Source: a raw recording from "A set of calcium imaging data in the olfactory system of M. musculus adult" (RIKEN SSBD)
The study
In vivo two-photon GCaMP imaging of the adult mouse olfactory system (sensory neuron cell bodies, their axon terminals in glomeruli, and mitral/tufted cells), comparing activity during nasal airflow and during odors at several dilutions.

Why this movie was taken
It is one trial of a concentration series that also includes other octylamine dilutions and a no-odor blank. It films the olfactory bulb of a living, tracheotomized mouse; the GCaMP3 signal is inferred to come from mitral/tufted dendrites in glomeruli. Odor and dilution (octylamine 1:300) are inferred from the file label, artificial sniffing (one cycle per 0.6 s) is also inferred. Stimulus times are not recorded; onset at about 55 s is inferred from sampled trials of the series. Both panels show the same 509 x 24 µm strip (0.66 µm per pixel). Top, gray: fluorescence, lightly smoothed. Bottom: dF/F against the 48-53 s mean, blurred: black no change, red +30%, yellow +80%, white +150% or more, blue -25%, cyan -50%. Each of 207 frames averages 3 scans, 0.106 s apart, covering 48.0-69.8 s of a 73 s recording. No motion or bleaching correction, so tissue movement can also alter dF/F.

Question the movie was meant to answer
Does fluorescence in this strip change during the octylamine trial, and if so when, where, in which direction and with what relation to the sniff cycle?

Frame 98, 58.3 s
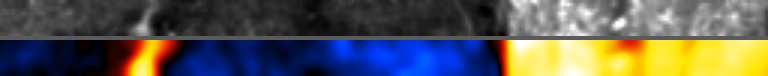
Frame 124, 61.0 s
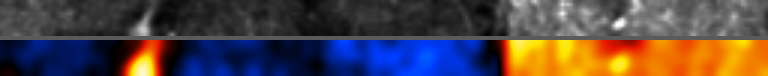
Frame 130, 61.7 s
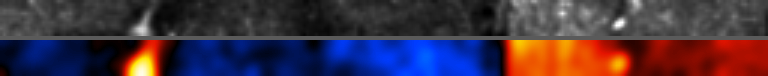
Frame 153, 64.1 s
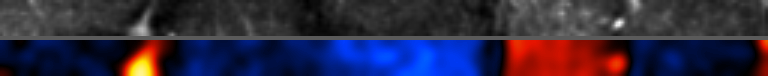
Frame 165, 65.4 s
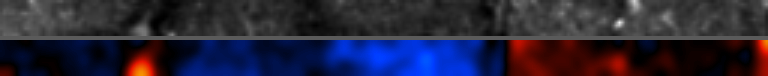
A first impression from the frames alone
Slow, non-sniffing, long-lasting calcium rise in a single cell-like structure. Seen: an almost invisible structure in the dark gap brightens from about 56.6 s, some 1.6 s after the glomeruli jump. It climbs smoothly to about +100% or more at its base with no 0.6 s ripple. It remains high at 64.1 s, about 3 s after the far-end glomerulus loses its drive, and reaches baseline only near 67.9 s. Neighbouring neuropil is suppressed meanwhile. Inference: the time course resembles an integrator more than a sensory-driven tuft. Candidates are an external tufted or juxtaglomerular neuron with a plateau, a late-recruited inhibitory neuron, or a non-neuronal cell if the reporter is expressed there. Its activity overlaps the suppression next door, so an inhibitory role is possible but untested. Notes report the rise at all dilutions but not in the blank.

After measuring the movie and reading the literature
One smell-centre cell responds late, outlasting the odor
In a mouse's smell centre, one cell body turns on about two seconds after an odor arrives and stays active about three seconds after it ends, in 4 of 4 odor trials but not in the single blank; in 3 of the 4 it clearly comes as two bursts.

What cannot be settled comes first. No file here has a static marker, a z-stack, a different odor duration or a second blank, so cell type and cause stay untested. My first reading, that the later activity answers odor end, was tested and came out against: the second rise starts before the main glomerulus has half-fallen in 3 of 4 odor trials.

What is seen is solid for one cell in one mouse. A body about 10 µm across, with one process running to the top edge of the strip, is dim at rest in all five movies. At octylamine 1:300 its soma begins to rise at 56.7 s, about 1.6 s after the strongest glomerulus, holds near +400% (display-derived, so approximate), and half-falls at 65.1 s, over three seconds after that glomerulus. The late, outlasting rise occurs in 4 of 4 odor trials and 0 of 1 blank. Soma sniff ripple is not detected in any of the four, although the glomerulus shows it strongly.

Three parts of the first description change. First, only the soma is late. The patch where the process meets the edge rises with the odor and is sniff-locked, and the process leads the soma by 0.3-0.4 s in 4 of 4 trials even after haze subtraction. That is the order expected if dendrite leads soma, but that the patch is this cell's tuft is inference. Second, a smooth plateau appears only at 1:300; in 3 of 4 trials there are two clear bursts with the same outline, which a simple integrator would not give. Third, an inhibitory role gains no support. One glomerulus darkens before the soma rises in 4 of 4 odor trials and also in the blank without any soma response; the adjacent one stays near baseline at the two weakest odors. At 1:100 the adjacent suppression starts around the soma's rise, so timing alone does not exclude a role there.

Movement is unlikely: static texture, registration and a neighbouring spot hold steady. Averaging three scans cannot create these seconds-long events.

A slow rhythm of 4-5 s reset by odor remains possible. Small events near 69 s are clear in 3 of 4 trials, but pre-odor events are inconsistent and the window is short. Shared late input is another option, since a nearby glomerulus has its own late bump at weak odor.

The nearest paper opened, PMC4219419, already describes slow, delayed responses in mitral cells and glomerular interneurons and occasional mitral off-responses. What remains is a worked example joining process and soma across dilutions: a new case of a known kind. The source paper could not be found or read.

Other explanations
1. Slow intrinsic or network rhythm of about 4-5 s reset by odor, 0.25, compatible with the explanation above. For: peaks near 59, 64 and 69 s; small pre-odor events in some trials. Against: the late event is weak at 1:2700 (1.9 SD), pre-odor events are inconsistent, and there is none in the blank; 22 s is too short.

2. Response to odor end (OFF), about 0.15 as the sole cause of burst two. Against: 3 of 4 minima precede g4's half-fall.

3. Single integrator or plateau, about 0.1. For: 1:300. Against: 3 of 4 trials dip and rise again.

4. Late shared input. For: g3 has its own bump at 62.7-63.3 s at weak odor. Against: soma-g3 correlation only 0.19-0.54. Untested as cause.

5. Movement into focus, under 0.05. Static texture left of the cell stays correlated 0.956-0.996 and to the right 0.961-0.997 (lower values coincide with real dimming). A neighbouring bright spot changes 18% at most. The one failed registration bin at 1:100, rerun on static tissue, shows at most 0.4 px. A small local z shift cannot be excluded without a static marker.

6. Out-of-focus haze: explains part of the early process signal (9.4-17.3 falls to 3.6-8.3 units), not the soma or the process lead.

7. Astrocyte, about 0.05. Against: single process leading, two bursts. No marker.

8. Inhibitory cell causing nearby suppression, about 0.05. Against: g2 suppression starts 54.9-55.2 s in 4 of 4 odor trials, before the soma, and occurs in the blank (-21%) with no soma response. For: at 1:100 g1 suppression starts at 57.0 s, around the soma's rise, so that order does not exclude it; at 1:300 it starts at 56.36 s, before the soma.

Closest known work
NEAREST, PMC4219419 (passages opened): two-photon imaging in mouse bulb, 15 s odors. Mitral cells and glomerular interneurons include slow-rise/slow-decay responses, most maxima later than 3 s; occasional mitral off-responses; none in almost 1000 eTC-odor pairs. Same: slow, late, odor-outlasting soma signals. Left as new: process and soma seen together in one cell, with two bursts at similar times over an 81-fold dilution range. It makes an external tufted OFF response less likely.

PMC3578271 (passages opened): juxtaglomerular ON, inhibited and OFF (3%) cells; OFF latency follows odor duration. Differs: synthetic dyes, short pulses, ON and OFF shown in different cells, and here the second burst is not locked to odor end.

PMC6597857 (passages opened): M/T excitation outlasting sensory input, often beyond 4 s, after single artificial inhalations.

PMC6397952 (passages opened): M/T responses to concentration steps, electrophysiology.

PMC3610170 (passages opened): apparent offset responses from sniff bursts in awake mice; here the sniff ripple is 1.67-1.68 Hz in all five movies.

PMC8059884 (abstract only): diverse glutamate input time courses to M/T cells.

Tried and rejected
- Drift/focus: registration, texture correlation, neighbouring spot, burst-shape correlation; rejected as main cause.
- Saturation: none in the cell box.
- Insensitive ripple test: rejected, g4 and top patch are detected. Ripple in the process is inconsistent: clear at 1:8100 and 1:100, at noise at 1:2700 and 1:300.
- Haze causing the process lead: rejected, lead unchanged in 4 of 4.
- OFF response as the plain account: came out against, 3 of 4.
- Processing: each frame averages 3 scans (0.106 s) and is lightly smoothed. That cannot create a 2 s delay, an 8 s response or dips lasting over 1 s, nor remove a 0.6 s ripple that survives in g4. The blurred map does spread the cell's signal, and its 48-53 s baseline includes small events at 1:100. A single narrow plane means the rest of the cell is unseen.
- Concentration effects: baseline brightness falls from blank to strong odor, so dilution is confounded with order or bleaching; no dose claim.
- Blank: field shifted 5.8 px and one trial only; ROIs moved. It is not neutral: g2 falls 21%, so residual odor or an airflow change is possible.

